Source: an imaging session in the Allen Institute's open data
# Somatostatin cells in the visual cortex of a mouse that runs, brakes and licks

This mouse was supposed to watch a flashing picture and lick when it changed. It did that, but it also kept a rhythm of its own: about every four seconds it braked, licked, and ran on. The somatostatin (Sst) interneurons of its visual cortex followed the rhythm. The same picture drove them about a quarter less during braking than a second or so later, as the mouse set off again. That swing, some of which may come from brain movement, rivalled their extra response to a changed picture, the event that earned the reward.

The session holds two more surprises. Sst cells in the second visual area rose about 30 ms sooner than those in primary visual cortex. And five cells behaved like a different cell type, falling with each picture and rising in the gaps.

## The circuit and the experiment

Other work has established that Sst cells inhibit the dendrites of pyramidal neurons. They collect excitation from many nearby pyramidal cells, through synapses that strengthen during repeated firing, and help large stimuli suppress their own cortical response (Adesnik et al., 2012, Nature). Sst cells and a second inhibitory class, the VIP cells, inhibit each other. Sst cells favour strong visual input and VIP cells weak input (Millman et al., 2020, eLife). Only the Sst side of this circuit was recorded here.

The animal was a four-month-old male, head-fixed and free to run, with the calcium indicator GCaMP6f in its Sst cells. Three depths were imaged in primary visual cortex (V1: 145, 221 and 321 µm) and three in the neighbouring lateral area (LM: 150, 225 and 285 µm), each about 11 times a second. There were 79 cells, 36 in V1 and 43 in LM, leaving out four possible second views of a cell at another depth.

For an hour, one of eight natural images appeared for 250 ms every 750 ms. The mouse knew them well, from 28 earlier sessions. A prompt lick after a change earned water, and an early lick postponed the change. The image changed 117 times, five of them with free water, and 161 flashes were left out. Five minutes of grey screen came before and after the task, and then ten repeats of a 30-second film.

The flashes drove 73 cells (35 in V1, 38 in LM), suppressed five and had a mixed effect on one. A typical driven cell brightened by 30% for its best image and was close to silent on the final grey screen. Ranges in brackets below are 95% confidence intervals within this one session.

## Sst responses sink with braking and overshoot on setting off

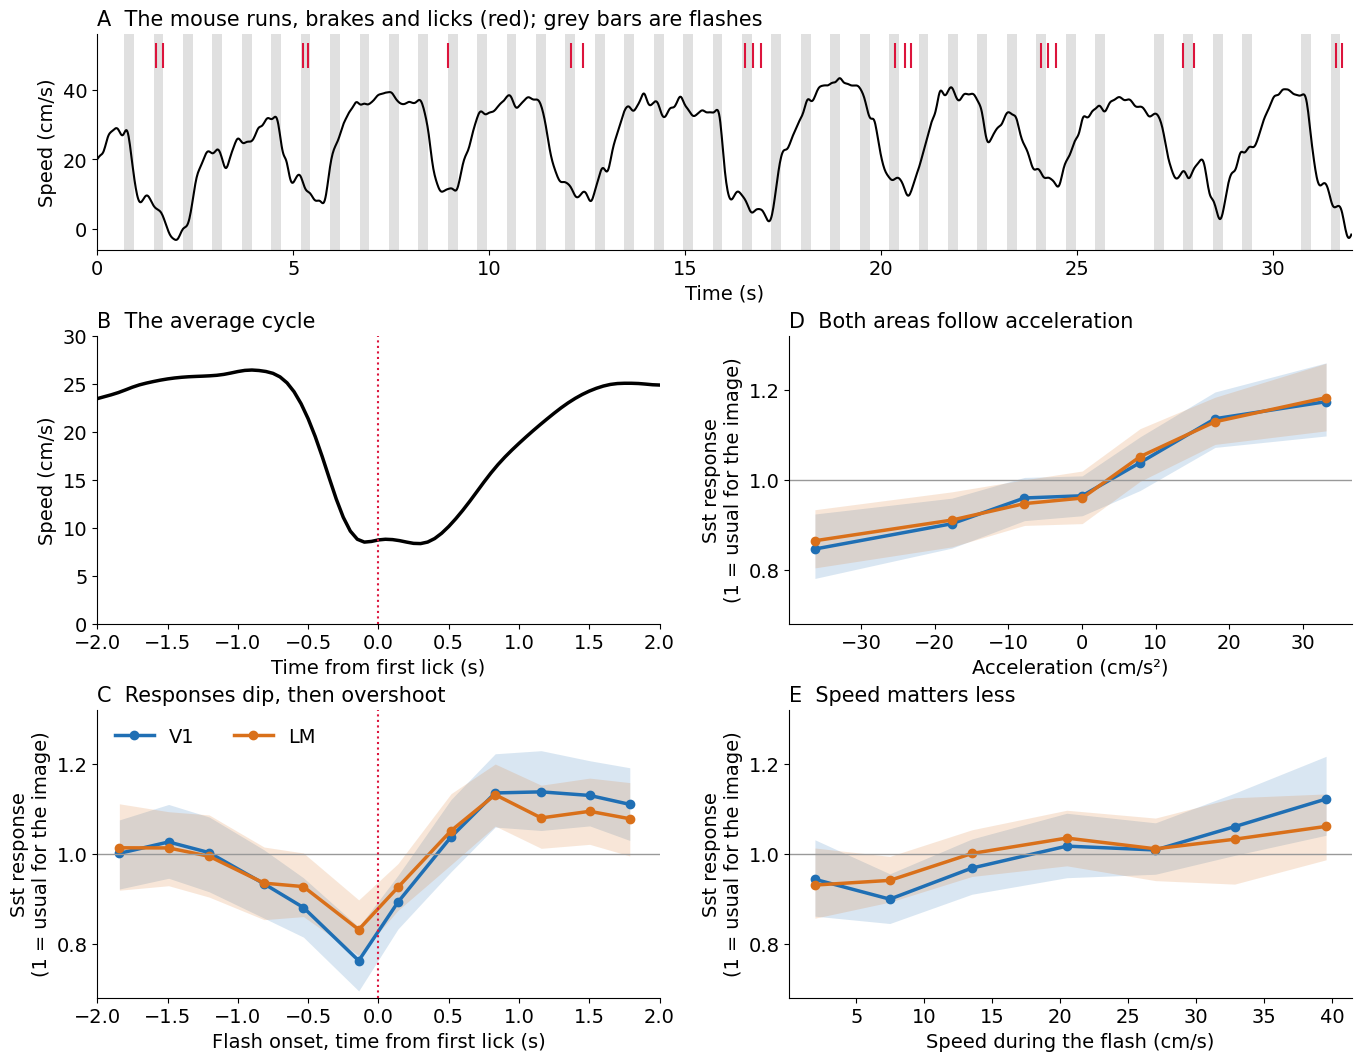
The mouse began 877 bouts of licking during the task, and only 69 earned water. After an unrewarded bout, the next came a median of 3.9 s later. Early licks aborted 784 of 917 trials, so an image typically stayed for about 30 flashes. The mouse was using its eyes too: after equal waits, it licked within 0.75 s of 70% of changes and 39% of repeats. In the average cycle, speed fell from 26 to 9 cm/s just before the first lick and recovered within two seconds (panels A and B).

Flashes that began in the 0.6 s before an unrewarded bout drew 82% of the usual Sst response in V1 and 86% in LM. Flashes about a second after the first lick drew 112% and 113% (panel C). The braking response was therefore 26% smaller than the setting-off response in V1 (22–30%) and 24% smaller in LM (20–27%). Chance alignments rarely gave more than 5%. The difference had the same sign in 68 of the 73 driven cells, for all eight images, and in each third of the hour.

Acceleration mattered more than speed (panels D and E). At nearly equal speeds, about 19 cm/s, responses were 19% smaller in V1 and 25% smaller in LM when the mouse was slowing than when it was speeding up. Fast running, compared with slow, added 18% in V1 and 12% in LM, but under 10% when the pace was steady. Licking itself was not needed, since the acceleration effect remained more than a second away from the start of a bout.

Braking also moves the brain and the eyes. V1 cells that dimmed when the mouse braked on the grey screen, probably by slipping out of focus, had the largest deficits, which reached over 40% at the deepest level. But the 38 cells whose resting brightness held within 1% still lost 23% of their response in each area. Pupil diameter changed by under 2%. Allowing for brain movement, gaze, eyelid and pupil together removed about half of V1's dependence on acceleration and a quarter of LM's. On flashes with little brain displacement the braking deficit was only 12–15%. The effect survives in both areas, but its full size is uncertain.

Running is known to increase Sst responses to visual stimuli, particularly large ones (Pakan et al., 2016, eLife; Dipoppa et al., 2018, Neuron). Here the increase belonged mostly to the start of each run. My guess is that a brief motor or neuromodulatory signal accompanies each push-off and raises the gain of Sst cells, or of the pyramidal cells that feed them. If so, dendritic inhibition is weakest just as the mouse commits to a lick. The dip cannot be called a cause of the lick, since braking is already under way.

## Sst cells in LM rise before those in V1

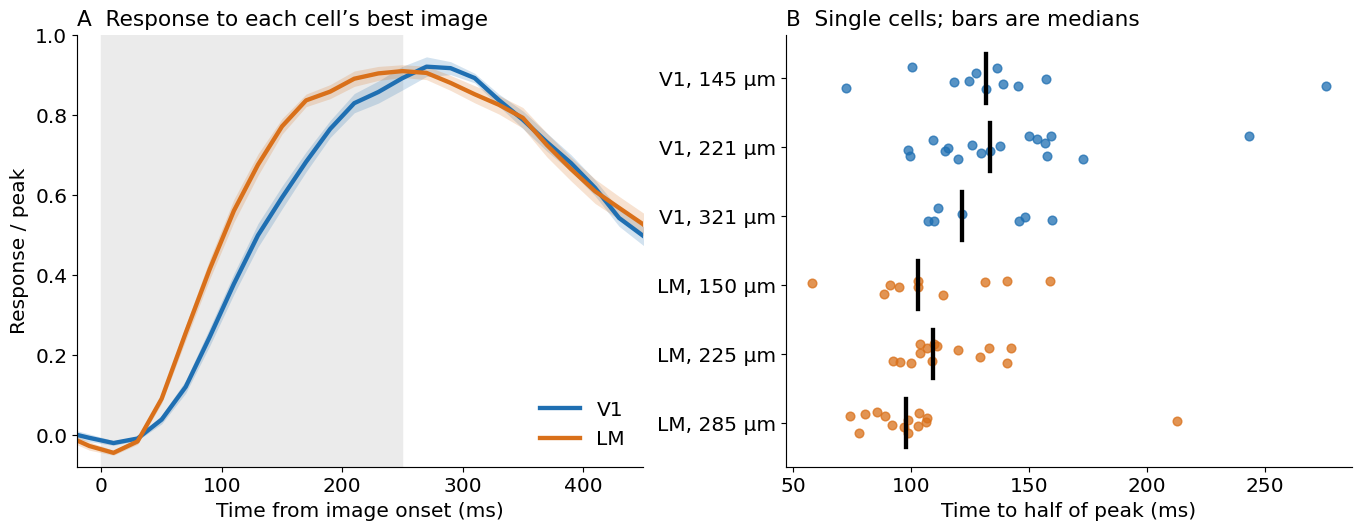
LM receives much of its visual input from V1, so its cells should come second. They came first. For their best image, LM cells reached half of their peak a median of 103 ms after onset, and V1 cells after 132 ms. The lead was 29 ms (17–43 ms), and it was already 22 ms at a fifth of the peak. Every LM depth (98–109 ms) was ahead of every V1 depth (122–133 ms), and the order held for all eight images. The fine Sst processes between the cell bodies agreed, at 79–81 ms in LM and 105–109 ms in V1.

Each cell kept its place in the sequence: rise times in the two halves of the task correlated at 0.87. Large responses were no earlier than small ones. A clock error is unlikely, because depths scanned 23 ms apart within an area agreed, and fast jolts of the brain lined up across areas to within about 10 ms.

This does not show that visual information reaches LM first. Calcium reports accumulated spikes, so a cell that fires an early burst reaches half of its peak before one that builds slowly. Because their input synapses strengthen with use, Sst cells may well lag their own pyramidal neighbours by a variable amount. A plausible reading is that converging input pushes LM's Sst cells over threshold quickly, while V1's wait for local activity to build. The two sites may also view different heights on the screen, and one screen refresh, about 17 ms, could then explain part of the lead.

## Each image recruits a different amount of Sst activity in each area

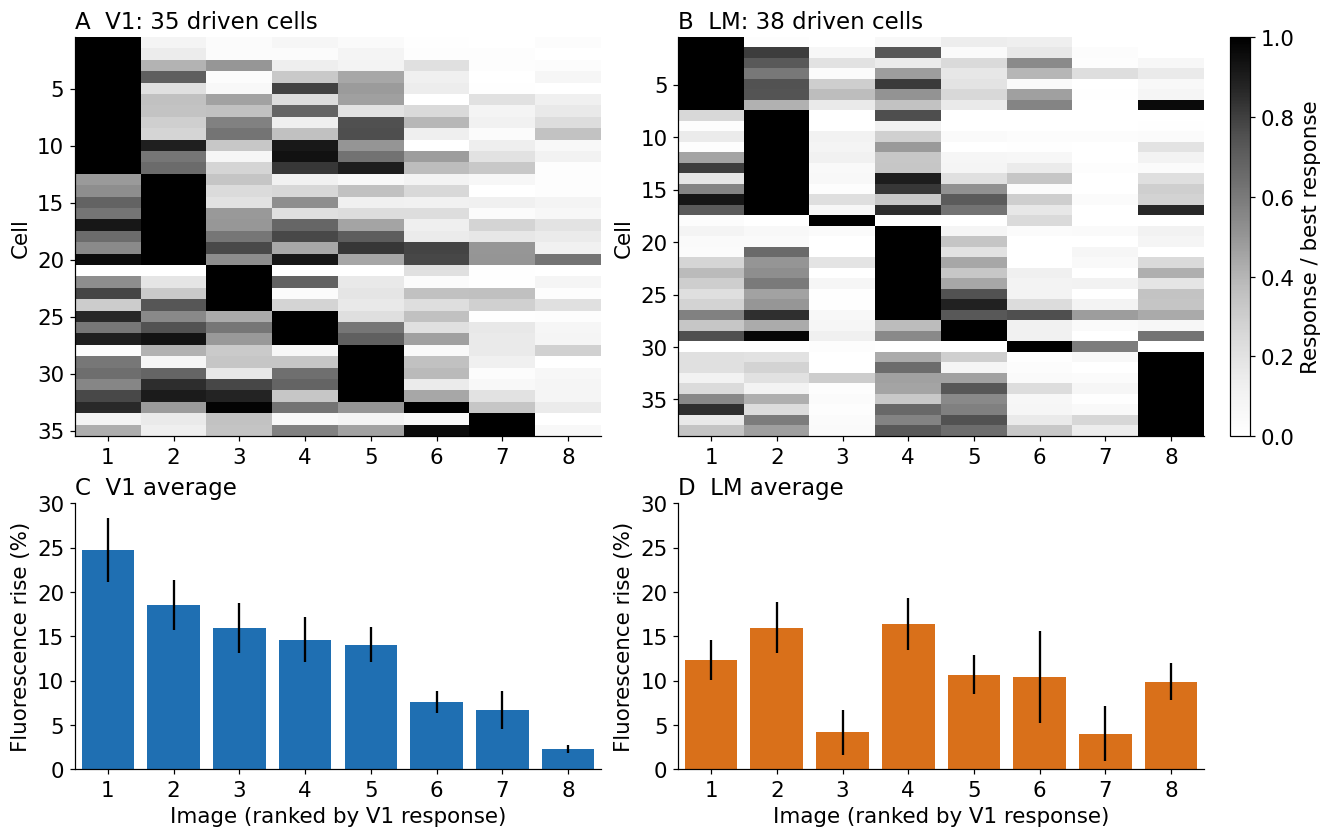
If Sst cells simply averaged over their neighbours, those in one patch would all rank the images alike. They agreed only in part. All 73 driven cells distinguished the images, and 55 responded at more than half strength to only one, two or three of the eight. Preferences were stable, with a median correlation of 0.97 between the two halves of the task. The population's response to a single flash identified the image 99% of the time on held-out stretches of the task, where chance is about one in eight.

The preferences did not cancel across cells. The V1 population brightened by 25% for its best image and 2% for its worst, although the images were matched in mean luminance. LM ranged from 16% to 4%, in a different order, and two cells supplied most of that 4%. Image 8 in the figure barely stirred V1, yet was the favourite of eight LM cells. Image 3 drove 13 V1 cells above half strength, but only one LM cell.

With each cell counting equally, depths within an area agreed on which images were strong (correlations of 0.76–0.97) better than depths in different areas did (0.31–0.66). So a patch of cortex about 400 µm wide shares a bias through its upper layers, on top of which each cell has its own preference.

The likely source of the bias is the contrast and texture in the part of the picture that each patch sees. Receptive fields were not mapped, so the difference between V1 and LM could reflect where they look as much as what they compute.

## A changed image adds little to the average response

Many visual neurons respond strongly to a fresh stimulus and then adapt. These Sst populations mostly did not. The response to a changed image was 1.07 times the response to the same image repeated in V1 (0.99–1.16), and 0.95 times in LM (0.85–1.06). After 30 or more repeats, V1 retained 96% of its early response and LM 85%.

A change signal does lie under that flat average. Changes could only arrive after the mouse had held off licking, which is the weak phase of its cycle. Compared with repeats at that phase, change responses were 18% larger in V1 (8–28%) and an uncertain 6% larger in LM. Other measures showed more, in both areas. The fine Sst processes responded about 30% more to changes than to average repeats, and the rare large calcium transients nearly doubled when each cell counted equally.

Individual cells also pulled in opposite directions. Against repeats at the same phase, 19 responded 35–90% more to a change, and ten responded at least 20% less. Early-rising cells leaned towards changes, but only weakly (rank correlations of about 0.3 in each area). One guess is that some cells inherit an adapting input, while others depend on one that builds with repetition.

These responses did not predict the mouse's errors. Their size was similar on the 69 rewarded and 43 missed changes, and the population identified the new image correctly on all 43 misses. Most misses, however, look like slow answers to a change that was seen: in 26 of them the mouse licked within a second, just after the deadline.

## The two areas fluctuate together

From one flash of an image to the next, Sst cells rose and fell together. The average correlation between two cells was 0.19 within V1, 0.11 within LM and 0.09 between areas, against zero for mismatched flashes. Weak as these links are, they add up: the summed responses of V1 and LM correlated at 0.51. Running, pupil, gaze and brain movement explained little of this, leaving 0.48. The braking cycle is thus only a small part of what the areas share.

Within an area, similar taste counted for more than proximity. Cells with similar image preferences correlated at 0.21, and cells with opposing preferences at 0.06. For cells at different depths, the correlation fell only from 0.16 within 100 µm sideways to 0.13 beyond 300 µm.

Nine very selective cells, each devoted to essentially one image, stood partly outside this chorus. Their best responses were twice as large as those of other cells (57% against 27%). Yet during that image they were half as correlated with their active neighbours (0.14 against 0.27).

This pattern would arise if most Sst cells drew on broad, overlapping pools of pyramidal cells under a common gain, while a few depended on a small set of strong inputs. The wiring is a guess, and some of the selective cells could be stray members of another class.

## Five cells are active in the gaps

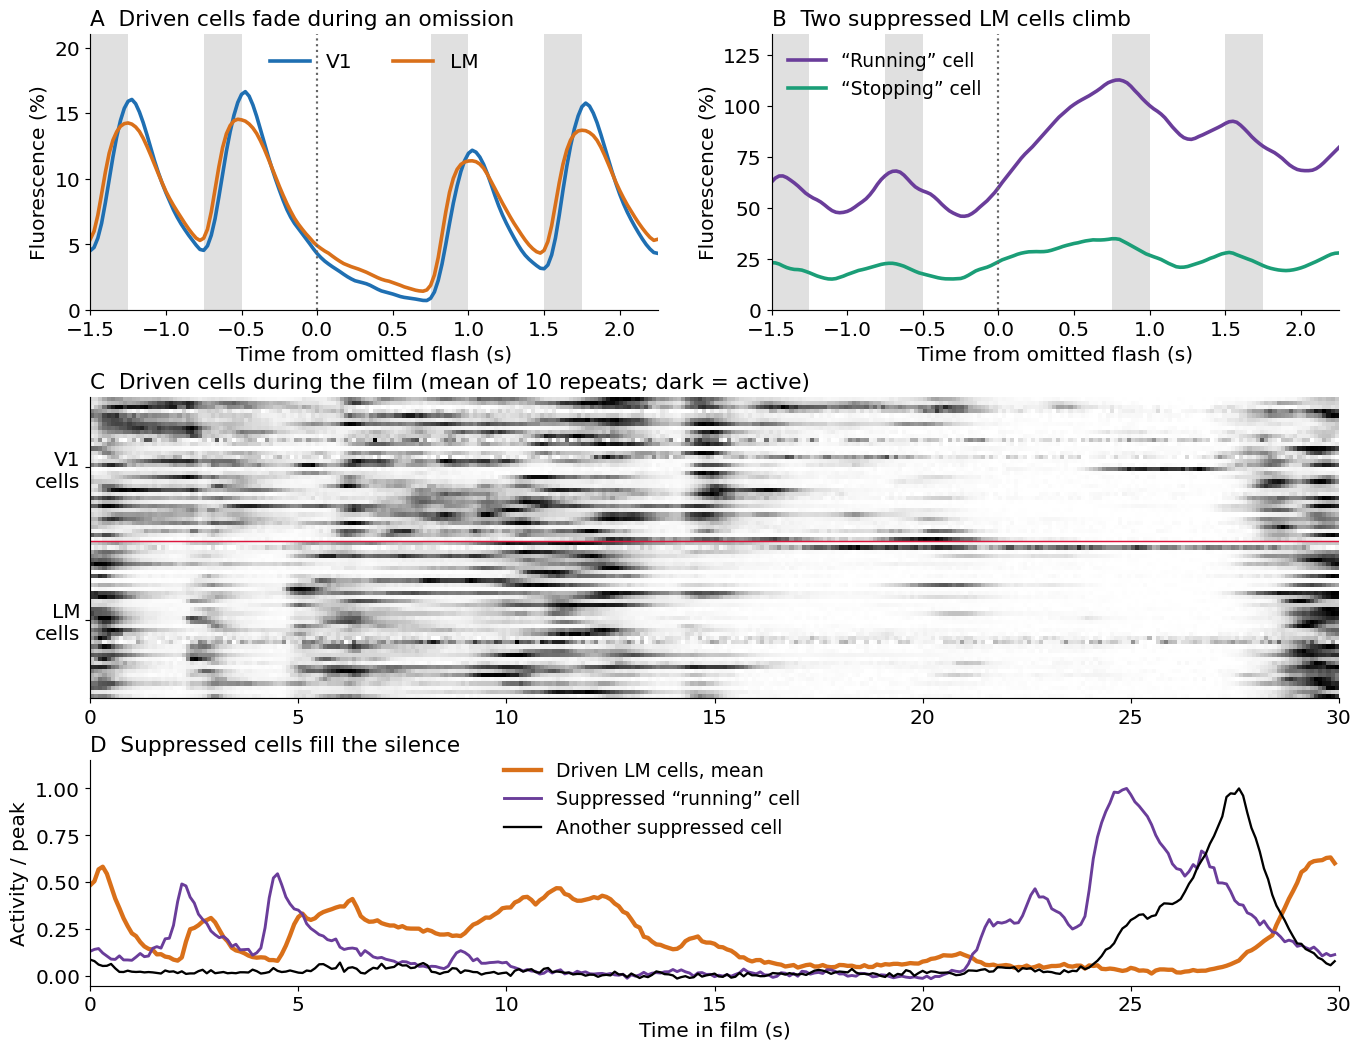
When a flash was omitted, the driven cells simply faded, and none gave a detectable response to the missing image (panel A). Five other cells, four in LM and one in V1, ran in the opposite phase. They climbed during each grey interval, peaked around image onset, and fell to a trough 0.3–0.5 s later. All lay at 221 µm or deeper. Their dips were present in the raw fluorescence while the surrounding tissue brightened, so the dips are not an artefact of removing background light.

Four of the five rose further during omissions. The strongest reached 107% above its baseline, against 55% at the same moment after an ordinary flash (panel B). This resembles VIP cells, which in this task are suppressed by familiar images and ramp up during omissions (Garrett et al., 2020, eLife). It need not signal a broken expectation. The same cell sat at 95% when the mouse ran in front of a steady grey screen, so most of its climb could be a return to its undisturbed level.

The suppressed cells did not form one team. On the grey screen, two were more active during running and two during stops. The stopping cells belonged to a group of four, all at 285 µm in LM, that brightened by 12–32% when the mouse stood still and did so in both grey periods. No V1 cell behaved that way. In both suppressed stopping cells the omission response shrank by about three-quarters when the mouse kept running, so it depended largely on slow or halted movement.

The simplest mechanism is that these cells are active by default and are inhibited whenever an image recruits the local circuit. Their identity is open. Sst cells that are active at low arousal are known (Nature, 2026; PMC13645642), but they make up under 1% of cortical inhibitory cells, so four in one field would be surprising. This mouse line also labels some fast-spiking interneurons, about 3% of labelled cells in upper V1 and up to 10% elsewhere (Hu et al., 2013, Frontiers in Neural Circuits), so some may not be Sst cells at all.

## A film switches the population on and off

The film roughly doubled the median cell's average activity, to 20% above its grey-screen level from 9% in the last ten minutes of the task. That need not mean films are special, because the flashes filled only a third of the time and the pupil was wider during the film. Responses were highly repeatable, with a median correlation of 0.93 between the averages of odd and even repeats.

The striking feature was a shared silence (panel C above). Activity ebbed from about 16 s into the film. From 22 to 27 s, 71 of the 73 driven cells averaged less than a tenth of their peak, and the median cell returned to its grey-screen level. The silence came on all ten repeats, whether the mouse was standing still or running at 30 cm/s.

Two of the suppressed LM cells reached their peaks in or at the very end of this stretch (panel D). On every repeat, both were more active there than in the busy part of the film. Their opposition to the driven cells therefore needs neither rhythmic flashes nor a reward. The other two changed little, and the V1 suppressed cell rose with the majority.

The silent passage probably offers little contrast or movement to these parts of the visual field, though the film's frames were not available to check. In that passage, the dendritic inhibition supplied by the driven cells should fall to about its grey-screen level, which may include steady firing too slow for calcium to show.

## What this session suggests

In this well-trained mouse, what was on the screen set the amount of Sst activity, over about a tenfold range in V1. The animal's braking and setting off then scaled it by up to a quarter. An image change added about a fifth to the average cell-body response in V1, and less in LM. These are measurements of calcium in one animal, with one site in each area, and the inhibition received by pyramidal cells is inferred. Two predictions can be tested elsewhere. Mice that run steadily should lack the four-second swing. And if LM's lead belongs to the area, it should persist when V1 and LM are recorded at matching positions in the visual field.

